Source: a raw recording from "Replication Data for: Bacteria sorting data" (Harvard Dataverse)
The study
Deterministic lateral displacement (DLD) uses flow through a microfluidic pillar array to sort particles by effective size. The deposit holds all videos and images of group A Streptococcus taken in the authors' device 1 and in batch.

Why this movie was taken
It is one of several short clips of passages along pillar rows, collected alongside outlet and reservoir recordings; it was not chosen for what it shows. The authors cropped it to about two pillar rows. Their label 'first Dc' probably means the array section with the first critical diameter. Flow runs left to right. The large fixed circles are pillars; small moving objects are inferred to be bacteria or clusters. The species is non-motile, so movement is passive; whether the bacteria were alive is not recorded. Top: transmitted light, probably brightfield, 40X. Bottom: the same frames, smoothed, with static background and pillar vibration subtracted; mid-grey means no change, dark and bright are optical contrast, and faint pillar outlines are artefacts. No fluorescent marker or stimulus is recorded. All 245 frames are shown; frame interval, scale, strain and flow rate are unknown. The source is JPEG-compressed.

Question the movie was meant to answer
What path do bacteria or clusters take relative to the pillar rows, and how do they behave as they pass the pillars?

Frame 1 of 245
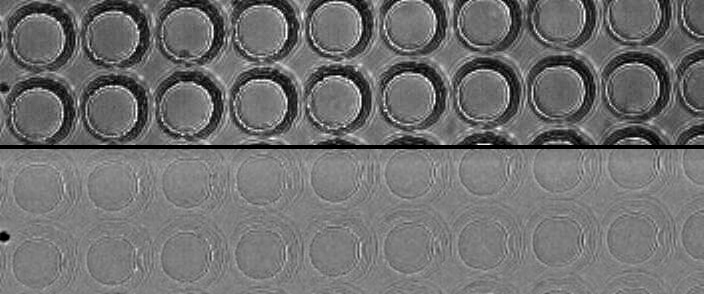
Group A Streptococcus is a non-motile coccus that divides along one axis, and its daughter cells often stay joined, so a culture typically holds single cells, pairs, chains and clumps. In this device, flow carries them through a pillar array whose rows are slightly tilted to the stream. In DLD generally, a particle smaller than the critical diameter stays in its streamline and zigzags, periodically crossing between rows. A larger one is pushed by each pillar into the neighbouring streamline and follows the row in "bump" mode. A chain has no single size: its effective size depends on how it is oriented, rotates or bends at the pillars. The movie tests which path bacteria take, and whether they tumble, deform, stick or break.

At the start, one probable bacterium or cluster is entering the lane between the two pillar rows, just upstream of the second row's first pillar. It stands out as a compact dark body after background subtraction. A second, much fainter body is barely detectable in the same lane, far downstream beside the sixth pillars, so the lane is not empty. Individual cocci are not resolved, so the dark body could be a small clump, a chain seen end-on or even debris. One frame cannot yet show its motion or mode, but this position will let us see whether it keeps to the lane or crosses the row.

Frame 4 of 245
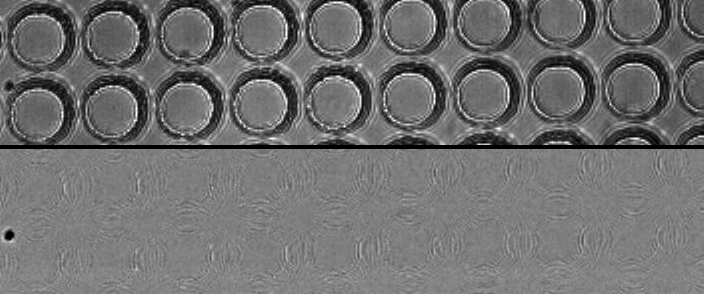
The flow is carrying the body up onto the shoulder of the second row's first pillar. It advances in small steps over these frames and drifts slightly toward the first row, so it is suspended and moving rather than stuck debris. Group A Streptococcus cannot swim, so this drift is passive: streamlines divide in front of the pillar, and the body is on the branch that bends over the side facing the first row and into the lane. That fits either DLD mode so far, because small and large particles alike must follow the diverging flow here. The modes should separate later, by whether the body stays in the lane or slips through a gap between pillars of the second row.

The body remains compact, with at most a slightly oblong outline by the end, so there is no clear tumbling, bending or break-up. A tight clump or short chain would fit, but this is a guess.

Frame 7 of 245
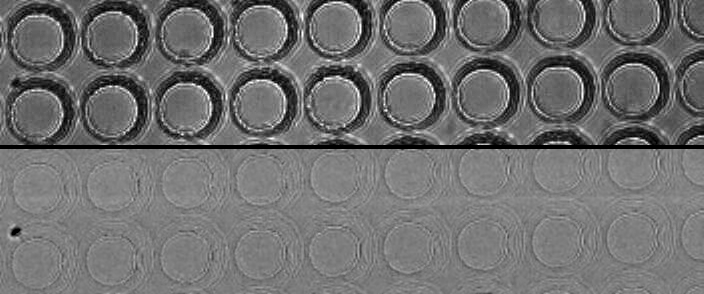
The flow is carrying the body along the shoulder of the second row's first pillar, toward the narrow gap with the first row. As it moves, its shape starts to show: the compact outline becomes oblong, with the long axis sloping along the pillar flank, roughly in its direction of travel. In shear near a wall, elongated particles generally rotate and spend most of their time nearly aligned with the flow. The body is therefore probably a pair, short chain or elongated clump turning into alignment, rather than a round clump. However, it now overlaps the pillar's dark rim, which could distort its outline, and a clump being stretched would look similar.

Alignment matters for sorting because it lets a chain present its narrow width to the pillar, lowering its effective size. The body advances steadily without sticking or shedding fragments. It has not yet passed the pillar, so its mode is still undecided.

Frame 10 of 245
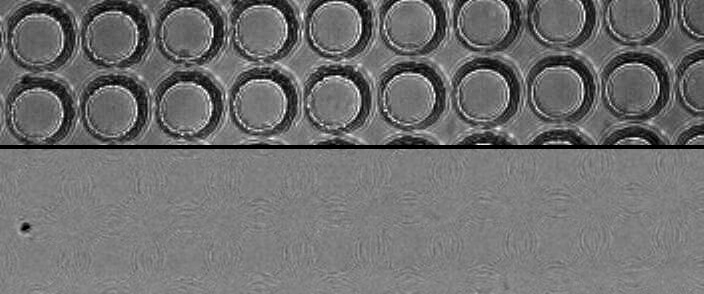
The flow is carrying the body into the narrow gap between the first pillars of the two rows, just before its closest approach to the first row. The body rounds the second-row pillar at a nearly constant distance rather than closing on it. Its steps lengthen from frame to frame, by about a third over this interval, which fits passive speeding as the channel narrows; any contact with the wall is not holding it.

Its outline stays elongated along the flank for most of the interval, then becomes shorter and rounder. That weakens my earlier suggestion of settled alignment. Short particles in shear generally keep turning, so a pair, short chain or lopsided clump could be rotating partly end-on, though refolding of a loose clump or overlap with the pillar's dark rim could look similar. No fragment separates from it.

This gap matters because, in DLD generally, whether a particle's centre fits within the slow stream next to the pillar sets its path. The body has not left the gap, so its mode remains open.

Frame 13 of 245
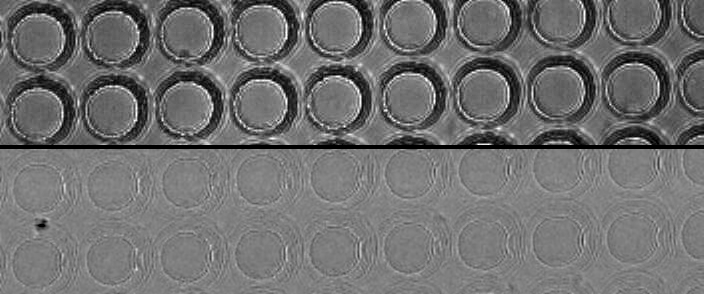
The flow is now carrying the body through the narrowest part of the gap, and by the end it sits just past the line joining the first pillars of the two rows. It moves without pausing, in steps roughly half as long again as those just before and about three times those at its entry, as expected where the same flow squeezes through a smaller opening. Its drift toward the first row is levelling off as the streamlines run parallel there.

The body's outline stays only slightly longer than wide, but its dark core narrows to a bar along the flow, then shows a smaller lobe toward the first row and downstream. A pair, short chain or lumpy clump turning in shear would probably look like this, but pillar-edge contrast could also create the bar and lobe; nothing detaches.

Against the pillars' inner outlines it lies close to mid-gap, but its edge touches the second-row pillar's dark rim. Its true wall clearance, which matters for DLD, is therefore uncertain. Its path beyond the gap will be the test.

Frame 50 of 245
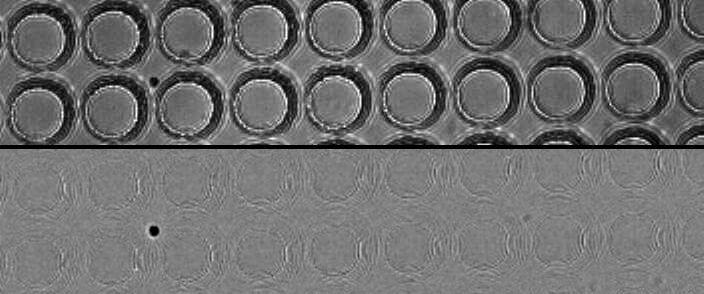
The flow has carried the body past the second row's second pillar, and it now lies at the mouth of the gap before the third. It remained in the lane past the first such gap instead of slipping through. That favours bump mode but does not prove it, since zigzagging particles also pass several pillars before crossing.

After each constriction the body drifts toward the second row, then levels off while its forward steps shrink to less than half. Streamlines spreading into the wider space and dividing ahead of the next pillar would explain this slowing without adhesion.

In the open space before the second pillar the body turns oblong and oblique, reaching almost twice as long as wide on the pillar's shoulder; it is round and dark again by now. The elongation began clear of any pillar rim, so contrast alone does not explain it. A lopsided clump or short chain turning from side-on to end-on fits better. Nothing detaches.

Farther downstream, a much fainter body also advances along the lane, probably smaller or out of focus. A tiny, slower body trails it past the seventh pillar, closer to that pillar. Two more faint bodies move along the next lane.

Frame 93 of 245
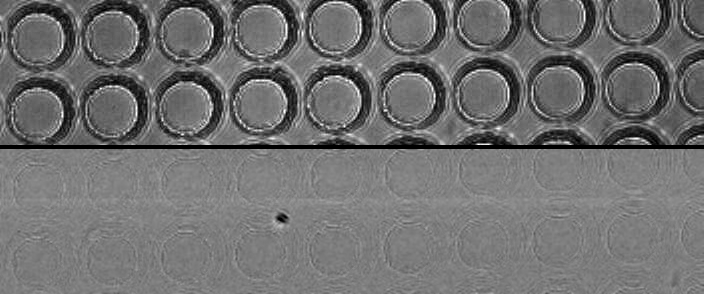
The flow has carried the body past the second row's third and fourth pillars, and it is now turning down the fourth's far flank. It has bypassed two more gaps in that row. It crosses the line joining each pair of pillars at the same place, near mid-gap, although the rows step sideways by about 4% of their spacing at every pillar. It therefore keeps pace with the tilt, which strengthens the case for bump mode.

Its steps lengthen about threefold as it enters the constriction, the same passive speeding as before, with no sign of adhesion.

The body stays compact before these two pillars, at the same distance where it was oblong before the second, so its orientation has probably changed. In the fourth gap it looks drawn out along the flow and then banded obliquely, where pillar-edge optics add to any rotation. Nothing detaches.

A much smaller, fainter body behaves differently. It leaves the lane behind the seventh pillar and is sinking slowly into the gap before the eighth, at about one-seventh of the main body's average speed. This is probably a small bacterium or pair taken by the weak flow that leaks between neighbouring pillars. Another faint body has entered the lane behind the main one.

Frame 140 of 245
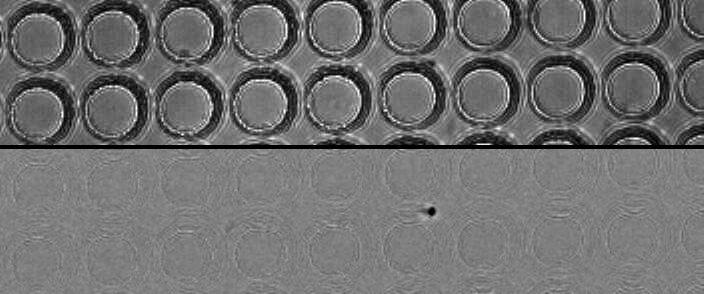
The flow has carried the body past the second row's fifth and sixth pillars, and it has again stayed in the lane. It now lies just beyond the sixth pillar, almost the same place in the array cycle as after the fourth, with nearly the same clearance from the second row. This is better evidence for bump mode than pillar count alone: a zigzagging particle should shift gradually across the gap as the rows tilt, whereas this one keeps pace with the tilt.

The flow is not simply parallel to the rows. The tiny body passes the line between the seventh and eighth pillars around frame 104 and lies clearly beyond it by the end, and an even fainter one drifts the same way between the first row's fourth and fifth pillars. In other DLD arrays, particles below the critical diameter follow the average flow while larger ones follow the tilt (PMC10043002), so this is what small bodies should do.

Before the sixth pillar, still in open space, the main body shows a second lobe on its trailing side. It then draws out along the flow with a thin tail as its steps roughly triple, and the tail is still visible now. Such an outline did not appear before the fifth pillar, so a short chain or lopsided clump is probably turning, with rim contrast exaggerating the tail. No separate fragment appears.

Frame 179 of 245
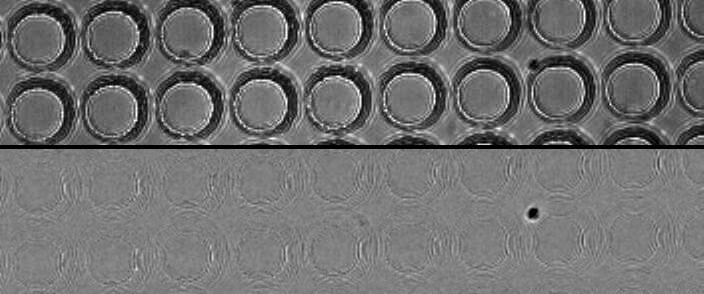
The flow has carried the body past the second row's seventh pillar and across the mouth of the next gap, and it is now being lifted onto the upstream shoulder of the eighth. It dips slightly toward the second row, levels off, then turns back toward the first row, as streamlines would if they divided ahead of the pillar. It has now bypassed seven gaps, including the one the tiny body slipped through, and it crossed the seventh constriction at the same mid-gap position as before. A body following the average flow should by now have shifted across the lane by about a quarter of the row spacing, so a long zigzag is becoming unlikely.

Its steps in this wider space are about half its average since the sixth pillar, but they never stop, so the slowing is probably hydrodynamic rather than adhesion.

The body is still slightly oblong before the seventh pillar, nearly round in the open space after it, then slightly oblique and uneven as it meets the eighth pillar's rim. That fits a lopsided clump or short chain still turning, with rim contrast adding to the last change. Nothing detaches. The much fainter follower keeps to the same lane, leaving the fifth constriction, possibly smaller or out of focus.

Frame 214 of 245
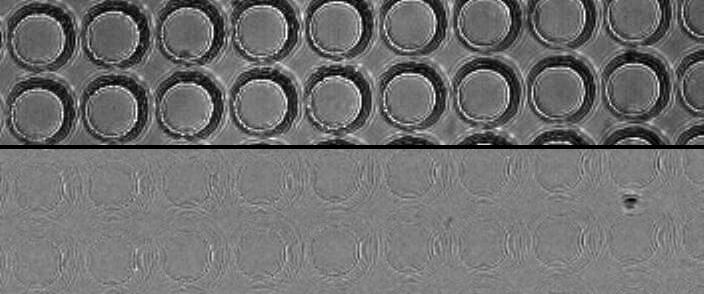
The flow has carried the body past the second row's eighth pillar and the gap beyond it, and is now driving it between the ninth pillars. It has bypassed eight gaps in that row and again sits close to mid-gap, as at the first and fourth pairs. It shows no progressive slide toward crossing, which further supports bump mode. Meanwhile another tiny body is creeping into the gap between the first row's fourth and fifth pillars, far more slowly than the main body, so fluid does leak across the rows.

The main body creeps through the open space, then its steps grow more than threefold as it turns toward the first row and levels off, again consistent with passive acceleration without adhesion.

It stays compact and rounded until it reaches the pillar rims, then appears fainter and split into bands parallel to them. This looks more like rim optics than break-up, and it makes shapes read inside constrictions unreliable evidence of stretching; rotation may still contribute. The faint follower has also passed the sixth constriction in the same lane. It may be large enough to be displaced too, and merely out of focus, so faintness alone does not report size.

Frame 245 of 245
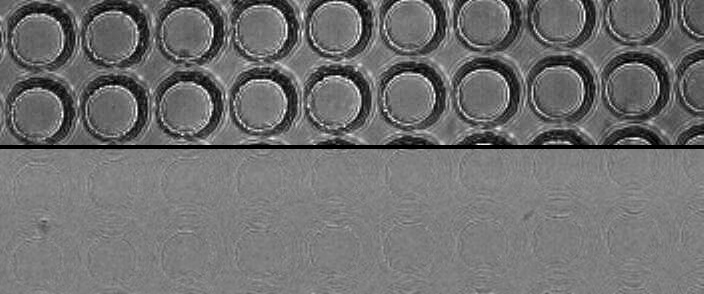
The flow has carried the main body past the second row's ninth pillar, across the next gap, over the tenth pillar's shoulder and out of view. It has now bypassed nine gaps and never crossed the row. Its steps are short in the open space and lengthen into the constriction, so it stays suspended to the end, with no sign of adhesion.

A third lane body enters along the first body's route and is the clearest chain-like form here. It is paler than the main body but distinct, narrow and between two and three times as long as wide, where the main body was nearly round at the same spot. As it meets the first pillar's shoulder it swings about 30 degrees into line with the flow, then blurs at the rim and ends near mid-gap between the first pillars. In DLD generally, such alignment presents a chain's narrow width to the pillar and lowers its effective size. A short chain is likely, but individual cocci are not resolved.

The faint follower passes the seventh pillars in the same lane and now lies obliquely before the eighth. The tiny body in the first row's gap has sunk farther but not yet passed the pillar line. The main body therefore fits bump mode in a flow that does leak across the rows; the third body's path is too short to judge.

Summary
Group A Streptococcus cannot swim, so its bodies move through the pillar array only as the flow carries them. Each pillar splits the stream. A body small relative to the critical diameter eventually slips between pillars of a row, whereas a larger one is displaced and follows the row.

One compact, probable bacterial cluster enters at frame 1 and passes the second row's first pillar around frames 10–13. It reaches the third pillar at frame 50, the eighth at frame 179, and leaves just before frame 245. It bypasses nine gaps without crossing. Its steps are about two and a half times longer in constrictions than in open spaces, with no visible sticking or break-up.

Two fainter bodies share the lane, one ahead from the start and one behind from about frame 58. A third, elongated body enters near frame 225 and turns into line with the flow at the first pillar. Tiny bodies do something different: one leaves the lane and slips between the second row's seventh and eighth pillars from about frame 56 to 144, and two others enter a gap in the first row.

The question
Largely answered for the main body, which follows the row in bump mode. It crosses each of nine constrictions at the same near-mid-gap position, within about 2% of the row spacing, while the rows step sideways by about a third of that spacing. If the average flow is horizontal, as the tilt implies, a body carried along with it would have shifted visibly across the lane. Row-parallel flow could mimic this, but the tiny bodies cross the rows, so fluid leaks between the pillars. The authors' own label for the clip, "displaced", agrees. Intermediate paths are known in other arrays (PMC10043002), and nine gaps are still fewer than the 23 or so expected per full zigzag.

At the pillars the main body changes speed and probably orientation. It is nearly twice as long as wide approaching the second pillar and clearly oblong before the sixth, yet nearly round at the same distance from the fourth, fifth and eighth. Rim optics should act alike at each pillar, so a lopsided clump or short chain is probably rotating; bands and tails inside the constrictions remain unreliable. Whether it is a clump or a short chain is unresolved.

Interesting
1. A tiny body crosses the second row at about one-seventh of the main body's average speed, passing the pillar line near frame 104. It trails the faint lead body seen at frame 50 and is not that body, which stays in the lane. A tilt of about 1 in 23 should send only a small share of the flow through each gap, so weak cross-flow could explain the slowness without wall adhesion. I am confident of the crossing, less so that the body is a single coccus or pair, or where it came from. Beads of known size would test this.

2. The third body is two to three times as long as wide and swings about 30 degrees into the flow direction over frames 230–238, before rim blur sets in. It is probably a short chain whose alignment lowers its effective size. I am fairly sure of the rotation, but its mode is unseen. A longer track with a membrane or DNA stain would count its cocci and show which path it takes.

3. The main body stays together through repeated constrictions, perhaps because incomplete daughter separation or surface adhesion holds its cells. I am fairly sure there is no large break-up, but unsure of cohesion or viability. Raising the flow rate, comparing dispersed cultures and using viability staining would test this.

